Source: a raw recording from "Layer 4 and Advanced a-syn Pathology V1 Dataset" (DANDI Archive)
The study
Alpha-synuclein preformed fibrils (PFFs), which seed Lewy-like aggregates, were injected into mouse primary visual cortex (V1). Neuronal calcium was then imaged in vivo, in layer 4 at 3-6 months and in another mouse line at 11-13 months. The files do not say which mice, if any, were controls.

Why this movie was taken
It is one of many raw recordings, not chosen for what it shows. Live Scnn1a-Cre:GCaMP8s mouse 1778, 5 months after injection (fibrils or control not stated), in a visual stimulation run labelled DG, read as drifting gratings; stimulus times are not stored. Two-photon imaging of GCaMP8s, targeted mainly to layer 4 excitatory neurons, brightens when they fire and does not label aggregates. Left: fluorescence. Right: dF/F in the same field against each pixel's 30th percentile, black 0% to white +63%; fine speckle is noise, embossed edges are tissue motion. Raw rate 10 Hz, 4 frames averaged, so 0.4 s per frame; 150 frames, 0 to 59.6 s, an excerpt (raw frames 451-1050 of 1500). Rigidly aligned, smoothed, fixed contrast. No bleaching correction stated. Scale unknown; orientation may be rotated or mirrored.

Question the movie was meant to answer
Which labelled cells in this V1 field change in calcium signal during the run, when, and are the changes isolated or shared between cells?

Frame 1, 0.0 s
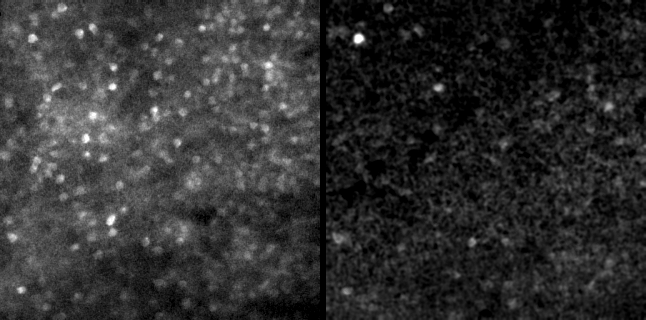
This field is a sheet of cortex in mouse V1, where Scnn1a-Cre directs GCaMP8s mainly to layer 4 excitatory neurons. These cells receive visual input from the thalamus and from one another, and pass it on largely to layer 2/3. When one fires, calcium enters through voltage-gated channels and GCaMP8s brightens; pumps and buffers then clear the calcium, so bursts outlast their spikes as somatic transients. Many small round somata stand out from a diffuse glow, probably neuropil, while the darker gaps may be vessels or sparsely labelled tissue.

Drifting gratings should recruit neurons according to their orientation and direction tuning. If fibrils were given, spreading synuclein pathology could alter that recruitment, but neither treatment nor aggregates can be read here.

The excerpt opens mid-run with sparse activity. One neuron is strongly elevated, at or near the top of the dF/F scale, and a handful of scattered others are raised more weakly, including one soma in the close-up. Most neurons sit near baseline, including several of the brightest somata, whose steady brightness more likely reflects indicator level or resting calcium than current firing. The raised cells are dispersed among quiet neighbours, but one frame cannot show whether they rose together or share a stimulus.

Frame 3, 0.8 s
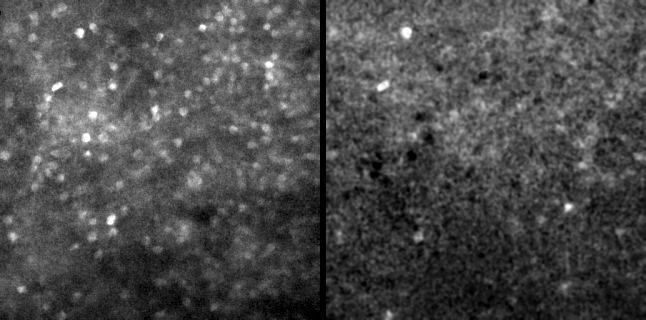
Activity passes from one set of neurons to another within less than a second. The cell that was strongly elevated at the start is fading by 0.4 s and has lost most of its signal by 0.8 s, so its spiking has probably stopped and calcium is being cleared. A different neuron is already rising at 0.4 s and reaches the top of the scale, an elongated one climbs from faint to saturated a step later, and a soma farther away brightens by 0.8 s. Their staggered onsets, with quiet cells between, look like separate responses.

By 0.8 s the neuropil also rises broadly, by about 14% in the upper half of the field and half that in the lower. Pooled calcium in many dendrites and axons could do this, as shared visual or arousal-related drive would produce. The resting somata keep nearly the same pattern and contrast through the rise, which argues against a large focus shift. Several resting-bright somata stay dark in dF/F, at or below their own baselines, so they are quiet at this moment and not joining the rise.

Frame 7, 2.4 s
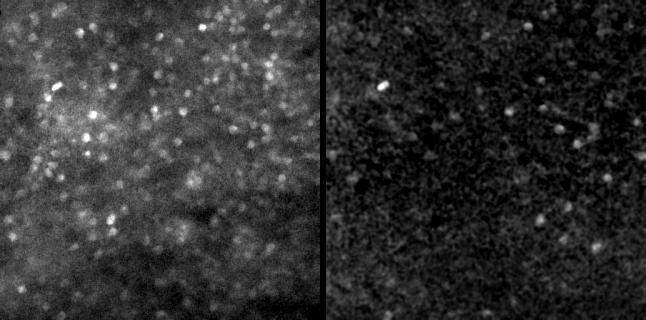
The population shifts from a broad, diffuse rise to sparse somatic firing. The neuropil stays raised at 1.2 s, then sinks stepwise to near baseline by 2.4 s, as pooled calcium would if shared drive waned; the somata keep their pattern and contrast as it falls, so a focus change is unlikely.

As the neuropil falls, scattered neurons light up, mostly in the right half of the field: one by 1.6 s near the centre, others between 1.6 and 2.4 s. Several also brighten in raw fluorescence, so they are not merely unmasked by the darker background. Their overlapping but staggered activity amid quiet neighbours suggests a partly shared recruitment, perhaps of similarly tuned cells, though no stimulus time can confirm this.

The round neuron near the upper edge fades from about 1.2 s to near baseline by 2.4 s, consistent with calcium clearance after a burst. The elongated one stays at or near the top of the scale throughout, so it probably keeps firing, although clipping hides its peak and slow clearance could contribute.

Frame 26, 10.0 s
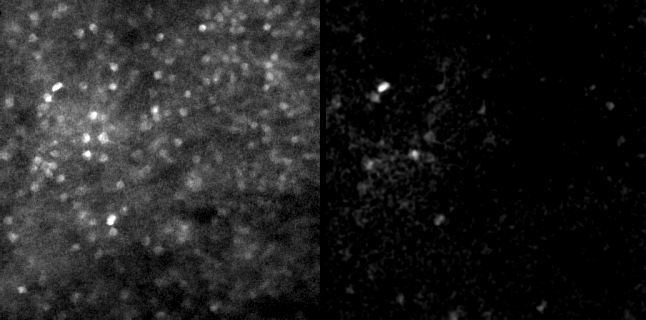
Different small ensembles take turns while the diffuse signal rises and falls. The right-half group is largely quiet by 3.6 s, so its members share an offset as well as an overlapping onset, which strengthens the case for common drive. By 3.6 to 4.0 s a different set has risen: one neuron near the upper-left edge, another a little lower and an upper-central one. The neuropil is raised again then and at 6.0 to 6.8 s. Recurring gratings or arousal fluctuations could cause this.

The elongated neuron falls to near baseline by 4.4 s, partly recovers by 6.4 s and is near saturation again by 9.6 to 10.0 s. It therefore has at least two active episodes, perhaps repeated drive, with its calcium cleared between them. An upper-left neuron peaks at 8.0 s and fades by 10.0 s. The very bright lower-left neuron bursts at 8.8 to 9.6 s while the field around it is dark, then decays, and a resting-bright soma left of centre rises at 10.0 s.

The broad darkening at 4.4 to 5.2 and near 10.0 s coincides with few raised cells, as reduced shared drive would produce. Tissue motion at 8.8 s blurs that frame only slightly and is not large enough to explain it.

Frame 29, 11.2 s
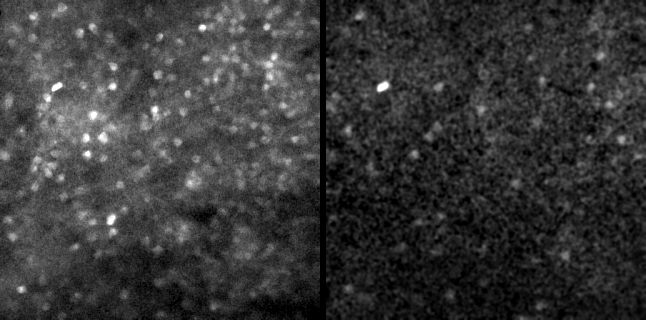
The diffuse signal returns across the field within one 0.4 s step, and beneath it weak, scattered responses continue to turn over. The rise is about 13%, similar in every quadrant, while the resting somata keep the same pattern and nearly the same contrast. That favours a synchronous return of activity in the neuropil over recovery from a focus shift, and GCaMP8s is fast enough to show one.

The elongated neuron stays saturated throughout, so it probably continues to spike, while its close neighbour, raised at 10.0 and 10.4 s, fades by 11.2 s. Two left-side cells raised at 10.4 s weaken by 10.8 s, and a right-side neuron peaks at 10.8 s and dims again, as brief bursts followed by calcium clearance would do. The resting-bright soma left of centre stays moderately raised. Elsewhere on the right, one soma stays raised from 10.4 s and another appears at 10.8 s and persists. These modest, staggered changes look like partly overlapping individual responses rather than one synchronous event.

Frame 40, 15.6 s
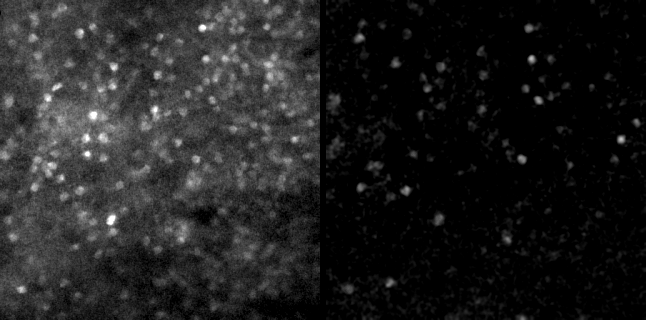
The population now moves through a longer relay of overlapping neuronal responses. At 12.0 s the elongated neuron, a cell to its right and one near the right edge are all strongly raised. These fade over the next 0.8 to 2 s, the elongated neuron reaching near baseline before 15.6 s, so its long episode has ended and its calcium is being cleared.

By 12.8 s another right-edge neuron and two left-side cells have risen. The right-edge neuron stays near or at the top of the scale until 14.8 s, suggesting sustained spiking. From 13.2 s an upper-right pair joins and nearby somata follow by 14.8 s, when about twenty neurons are active at once, a shared recruitment perhaps reflecting similar tuning or common input.

The lower-left neuron is active again, in bouts around 13.2 s and 14.4 to 15.2 s, so its high resting brightness does not keep it from responding repeatedly. The diffuse signal rises at 14.4 to 15.2 s, then drops by about 12% field-wide at 15.6 s. The somata hold their pattern through that drop, so falling neuropil activity explains it better than a focus shift.

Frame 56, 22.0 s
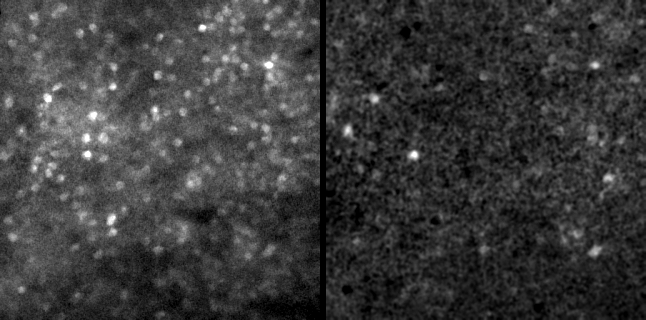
The layer 4 population goes from weak, scattered responses to a stronger, shared recruitment around 20 s, which is largely over by 22.0 s. At 16.8 s the diffuse signal is low and most responses have faded, but one resting-bright upper-left neuron fires conspicuously; it is quiet by 17.6 s, an isolated burst. A right-edge neuron is raised from 17.2 to 20.0 s, suggesting longer spiking, and the resting-bright soma left of centre bursts at 18.0 s.

By 20.0 s at least eight dispersed neurons are elevated together, two of them near the top of the scale. Several outlast the diffuse signal's fall at 20.8 s, and some brighten in raw fluorescence, so neuropil contamination cannot explain them. Similarly tuned cells sharing thalamic or local input is a plausible cause.

The ensemble does not end in unison: an upper-right neuron peaks at 20.8 s. The diffuse signal then sinks to one of its lowest levels at 21.2 to 21.6 s and rises by about 20% in one step at 22.0 s, evenly across the field. The left-of-centre soma peaks with that rise, about 4 s after its burst at 18.0 s. A few somata stay black inside the raised neuropil, at or below their own baselines, so not every cell shares the drive. Stable soma patterns make a focus shift an unlikely cause.

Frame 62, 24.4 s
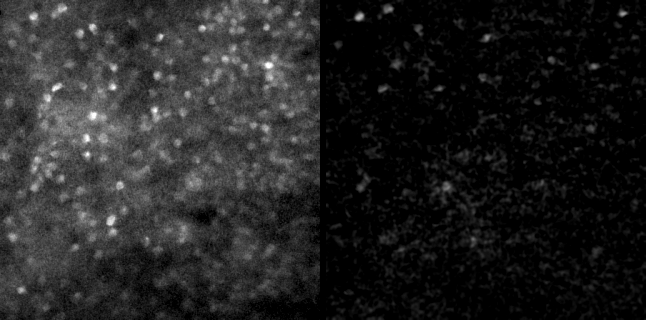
One small ensemble gives way to another as the remnants of the 20 s recruitment clear. The resting-bright left-side soma, strongest at 22.0 to 22.4 s, fades to near baseline by 23.6 s. A close group of right-side neurons brightens at 22.4 s and weakens by 23.2 s; the nearby neuropil rises with them, suggesting shared local input. Another resting-bright neuron in the upper right stays raised until 24.0 s, consistent with sustained or repeated firing.

At 23.6 s a pair near the upper-left edge and an upper-central neuron switch on almost together and intensify by 24.0 s, when another upper-left neuron joins. They brighten far above the neuropil, so this is real, partly synchronous recruitment. One of the pair, the upper-central cell and the later upper-left cell had also risen together at 3.6 to 4.0 s. The same group has therefore reassembled 20 s later, as a returning stimulus or a recurrent local circuit would cause.

The diffuse signal falls at 24.4 s, mainly in the upper half, as these responses weaken. Few resting somata dim with it and their pattern is unchanged, so waning neuropil activity is more likely than a focus shift.

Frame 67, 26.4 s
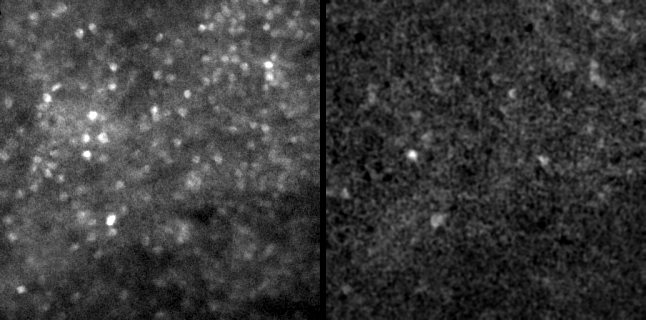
A resting-bright neuron left of centre fires strongly while most of the previous ensemble switches off. It is faintly raised at 24.8 s, jumps to a high level by 25.2 s and is near the top of the scale at 26.4 s, so it probably keeps spiking. It does so while the diffuse signal is low, so neuropil contamination cannot explain it. This is the same neuron that burst at 18.0 s and at 22.0 s, so its responses are returning about every 4 s, as they might if a preferred stimulus came round repeatedly.

The pair near the upper-left edge weakens from 24.4 s and is no longer raised by 26.4 s, as calcium clearance after a burst would do. In the upper right, two adjacent neurons are weakly raised together from 25.2 s, perhaps through common input. Two cells nearer the centre stand out by 26.4 s, although one's crescent-shaped signal suggests slight movement may contribute.

The diffuse signal begins returning in the lower field by 25.2 s, then rises by about 10% field-wide within one step at 26.4 s. The resting somata keep their pattern and contrast, so a return of shared drive fits better than a focus shift.

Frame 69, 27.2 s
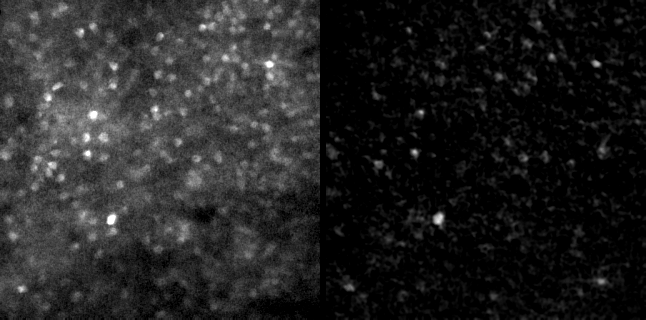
A very bright neuron in the lower left fires strongly as the left-of-centre neuron's response winds down. It is only modestly raised at 26.4 s, nearly saturates within one step at 26.8 s and stays high at 27.2 s, though weaker, as a spike burst followed by early calcium clearance would do; it burst in the same way near 9.2 s. The left-of-centre neuron weakens at both steps, so its firing has probably slowed or stopped.

In the upper-right pair, activity narrows to the brighter soma, which stands out more clearly at 26.8 s and remains raised while its neighbour fades; any common input did not keep them active together. A lower-right neuron stands out weakly from 26.8 s. The two cells nearer the centre are no longer distinct, weakening the case that they had fired.

The diffuse signal falls by 26.8 s and is near or below baseline almost everywhere by 27.2 s, so its return was brief. The fall is similar in every quadrant and the soma pattern holds, which favours falling neuropil activity. Embossed edges at both steps show slight tissue motion, so the faint somata now visible may not be new responses.

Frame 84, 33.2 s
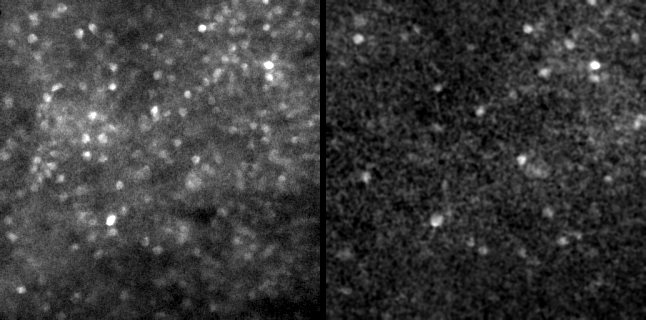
The active set turns over again, and by the end of this interval several neurons have resumed or maintained strong firing. The lower-left neuron has mostly decayed by 28.4 s, as calcium clearance after its burst would do, then is strongly raised again at 33.2 s, a new episode.

At 28.0 s several dispersed neurons brighten as the diffuse signal rises. Two on the right remain visible at 29.2 s after that signal collapses, then weaken by 30.4 s. The resting-bright neuron left of centre fires at 28.8 s and peaks at 29.6 to 30.0 s, again about 4 s after its previous burst. Both members of the upper-right pair are strongly raised by 30.4 s, and the pair stays above its surroundings through the low diffuse signal at 31.2 and 32.0 s; its brighter member saturates by 33.2 s. This renewed coactivity supports shared input, though the cells' amplitudes diverge.

A right-of-centre neuron is strong by 32.8 to 33.2 s, and an upper-left one is raised from 32.0 s. The diffuse signal has now reached lows near 16.8, 21.4, 24.8, 29.0 and 32.0 s, also about 4 s apart. A regularly repeated grating could pace both the neuropil and single cells, although no stimulus times are available to confirm it.

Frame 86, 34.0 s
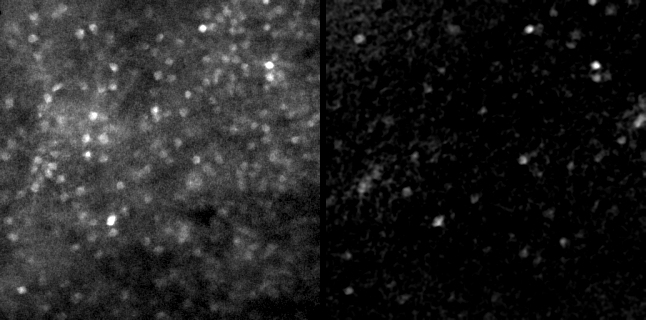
A core of strongly active neurons outlasts a field-wide fall in the diffuse signal, while weaker members of the 33.2 s group drop out. The upper-right pair stays raised, its brighter member at or near the top of the scale, and a resting-bright neuron near the upper edge strengthens by 33.6 s and holds. The lower-left neuron remains elevated but weakens. These cells stand out from dark surroundings, so neuropil contamination cannot explain them; they are probably still spiking, with slow calcium clearance contributing. A right-edge neuron strengthens by 33.6 s, then eases slightly.

The right-of-centre neuron holds its height above the falling neuropil, the upper-left one declines after 33.6 s, and two others nearer the centre fade sooner, so the ensemble does not switch off in unison.

The residual diffuse signal lies mainly on the right at 33.6 s but on the left at 34.0 s. The resting somata barely change meanwhile, so this looks like neuropil activity waning at different times in different parts of the field, not tilt or defocus.

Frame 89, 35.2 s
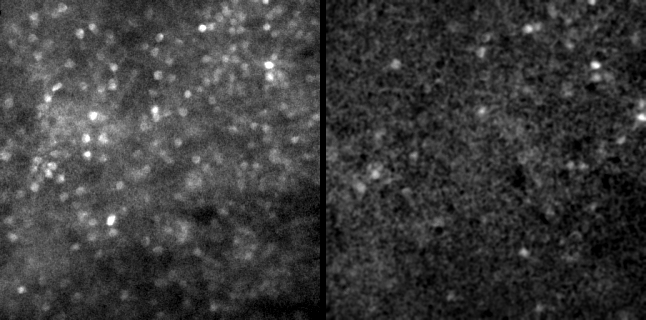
A close group of left-side neurons fires briefly together as most of the remaining 33.2 s ensemble shuts down. At least three neighbouring somata are strongly raised at 34.4 s, including the resting-bright neuron left of centre, along with another in the upper left. They rise while the diffuse signal is still low, and the strongest also brightens in raw fluorescence, so neuropil contamination cannot explain them. They hold at 34.8 s and weaken by 35.2 s, though some are still above baseline, as a short shared burst followed by calcium clearance would look; common local input is plausible.

The lower-left neuron keeps declining, and the upper-left and right-of-centre neurons fade by 34.8 s. The upper-right pair remains raised, though its dimmer member weakens by 35.2 s, while a right-edge neuron strengthens to near saturation, suggesting continued spiking.

The diffuse signal recovers mostly by 34.8 s while the soma pattern stays the same, so returning drive is the likelier cause. Scattered black spots mark cells at or below their own baselines. The faint new somata at 35.2 s remain uncertain.

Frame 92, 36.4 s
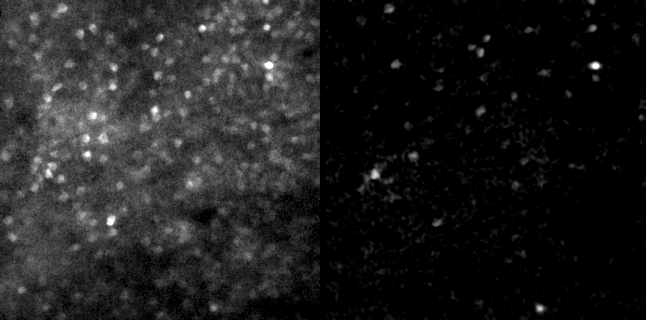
A group of upper-central and upper-left neurons joins the activity as the upper-right pair's brighter member keeps firing strongly. One upper-central soma, already raised at 35.2 s, strengthens at 35.6 and 36.0 s as two immediate neighbours emerge beside it. All three weaken by 36.4 s but still stand out after the surrounding neuropil has darkened, so shared local input is plausible. An upper-left neuron follows a similar course, and another near the upper-left edge rises by 36.0 s. One of the upper-central cells and these two upper-left neurons were also raised together at 3.6 to 4.0 s and at 23.6 to 24.0 s. A recurring ensemble, perhaps of similarly tuned cells, fits better than chance overlap.

The right-edge neuron stays high above its neuropil through 36.0 s, then drops to barely raised at 36.4 s. The resting-bright neuron near the upper edge also declines.

The diffuse signal drops by about 14% field-wide at 36.4 s, after darkening first at lower right. Slight motion distorts somata at 36.0 s, which makes two changes uncertain: a left-side soma vanishes at 36.0 s and returns brightly, while a lower-edge neuron dims and recovers.

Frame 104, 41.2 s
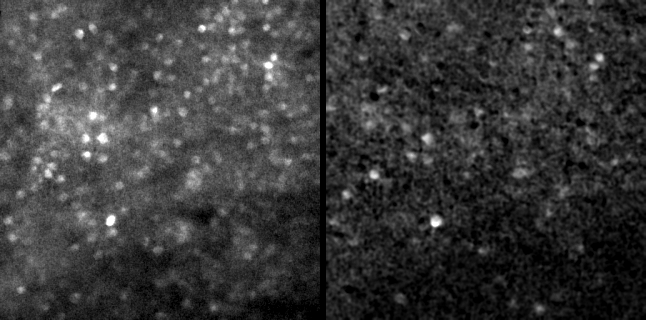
A left-side neuron fires for about three seconds while its neighbours and more distant cells join only briefly. It is strong from 36.4 s, reaches the top of the scale by 37.2 s and stays high through 38.8 s, in both low and high diffuse signal, so the return left uncertain at 36.4 s now looks like real firing. An adjacent soma and the resting-bright neuron left of centre are raised with it at 37.2 s, as is a right-of-centre neuron that also brightens in raw fluorescence but is fading by 38.0 s. Common input could explain the shared onset, but not their different durations.

The upper-right pair's brighter member winds down after 37.2 s, while a soma just beside it is raised at 38.0 s and again at 41.2 s. A few lower-right cells are raised at 38.8 to 39.6 s. By 40.4 s most responses are weak, consistent with calcium clearance, and the diffuse signal has been near its low again at 36.8 and 40.0 s, keeping its roughly 4 s spacing.

At 41.2 s the lower-left neuron is strongly active again, and the long-firing left-side neuron and a nearby resting-bright soma are raised. The diffuse signal returns in the same step across the field, so shared drive is a likely cause, though some somata stay at or below baseline.

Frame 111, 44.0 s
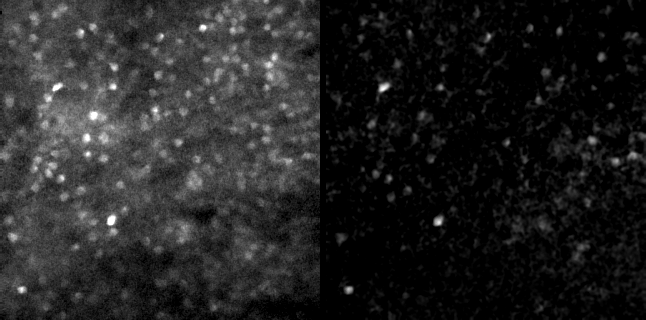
One left-side ensemble shuts off as neurons elsewhere take over, so activity again passes between small groups. The long-firing left-side neuron, its resting-bright neighbour and the resting-bright neuron left of centre stay raised from 41.2 to 42.4 s, while the diffuse signal falls and returns. All three lose their strong signal by 43.2 s, and the first clearly dims in raw fluorescence. That fits overlapping input followed by calcium clearance.

The lower-left neuron runs out of step with them. It drops by 42.0 to 42.4 s while they stay strong and is raised again at 43.2 s after they fade, so common drive does not explain all their firing.

Of two neurons near the upper edge, one peaks around 42.4 s and the other by about 43.2 s before declining. The elongated neuron, strongly active in the first 13 s, rises again by 43.2 s and is near saturation at 43.6 s, a further episode after a long silence. Two right-edge neurons stay raised from about 42.0 s, with a neighbour and nearby neuropil joining later, perhaps through local input.

The diffuse signal surges at 42.8 s to about 15% above its average, then collapses by 44.0 s, least at lower right; the soma pattern changes little, so waning neuropil activity is likely. A lower-left-corner soma nevertheless brightens, including in raw fluorescence.

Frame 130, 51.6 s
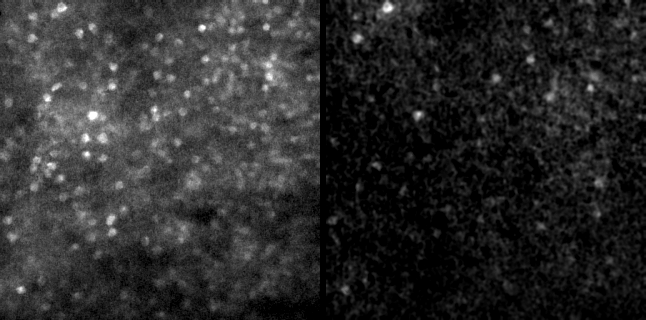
Activity keeps passing between small groups, sometimes between neighbours. The elongated neuron fades by 45.2 s, consistent with calcium clearance. The lower-left neuron dips then and saturates by 46.0 to 46.8 s, together with the soma touching it. Both brighten in raw fluorescence and fade by 48.0 s, which suggests shared input or, in part, signal spillover. Several right-side neurons rise in the same seconds. The soma pattern departs more than usual at 44.8 s and somata are distorted at 45.2 s, so slight movement makes the dip uncertain as a pause in firing.

By 48.0 s an upper-left neuron, an upper-central pair and a loose left-side group are raised instead. The upper-left neuron and the upper-central pair are the cells that came on together near 36.0 s, so part of that ensemble returns after 12 s. At 49.2 s another left-side neuron and an upper-right one fire strongly, brightening in raw fluorescence. By 50.4 s the left-side neuron weakens as its close neighbour, the recurrent left-of-centre cell, strengthens, so their responses overlap but peak at different times. By 51.6 s both are quiet and the upper-right cell is weak, while two neurons near the upper-left edge and a resting-bright left-side soma are raised.

The diffuse rise at 46.4 s leaves some somata black, at or below their own baselines, and recedes unevenly while the soma pattern is steady, as neuropil activity would.

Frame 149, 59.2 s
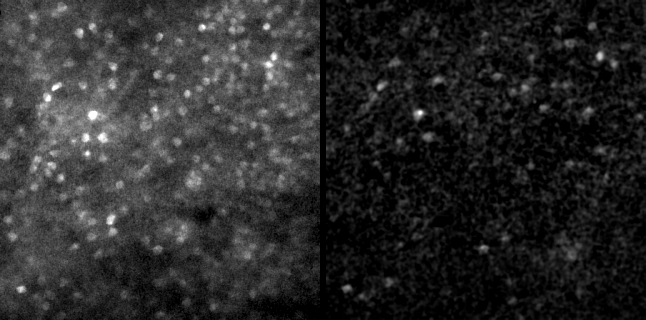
A broad recruitment near 54.4 s, with about twenty neurons active at once, includes two neighbouring resting-bright left-side neurons that later separate. Both are raised for much of 52.8 to 55.2 s, the lower one strengthening most. Both are near baseline by 56.8 s, but the lower returns first at 58.0 s and the upper at 59.2 s, as the lower weakens. Shared input is plausible, with individual tuning or spiking setting each cell's course.

On the right, one neuron stands out at 52.4 to 52.8 s and is quiet by 54.0 s, a brief response that overlaps a few weaker ones. Another rises at 54.0 s, peaks at 54.4 to 54.8 s and declines before a cell to its right saturates at 56.8 s; that cell fades by 58.0 s, consistent with calcium clearance. At 56.0 s the upper-left edge cell and the upper-central one that were raised near 24 and 36 s fire together again.

At 54.4 to 55.2 s several upper-right neurons and the surrounding neuropil rise together, possibly from regional drive. The diffuse signal later shifts to the lower field. Slight motion blurs 56.0 s, but the soma pattern is otherwise steady, so regional neuropil activity is the simpler reading. By 59.2 s an upper-right neuron and the elongated upper-left one are newly raised: recruitment stays sparse and only partly shared.

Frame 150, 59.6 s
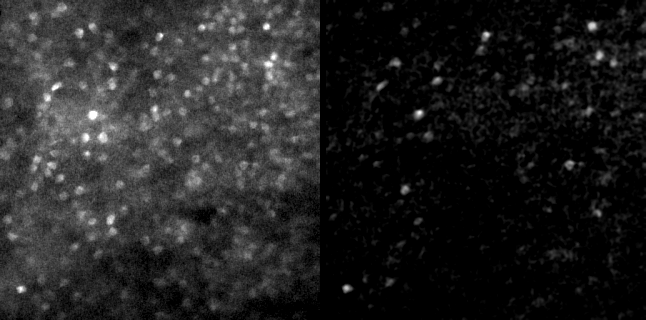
Several dispersed neurons switch on within the final 0.4 s, even as the diffuse signal falls across most of the left and lower field. An upper-central neuron, a left-side soma well below the resting-bright pair and a right-side cell brighten in both dF/F and raw fluorescence, and a neuron near the upper-right edge strengthens. Neuropil contamination therefore cannot explain these rises; near-synchronous firing from shared input is plausible. The upper-central neuron and a weaker upper-left one also fired together near 24, 36 and 48 s, so part of that recurring ensemble may be returning.

The upper member of the resting-bright pair stays strongly raised while the lower remains weak, so they are still out of step. The elongated upper-left neuron eases slightly, and a lower-central soma loses its signal and dims in raw fluorescence. The diffuse signal persists mainly at the upper right, while the resting somata keep their pattern.

The excerpt ends as it ran: small, changing groups of neurons, partly shared in timing and sometimes recurring, among mostly quiet cells. Without stimulus times or treatment, neither tuning nor a synuclein effect can be inferred.

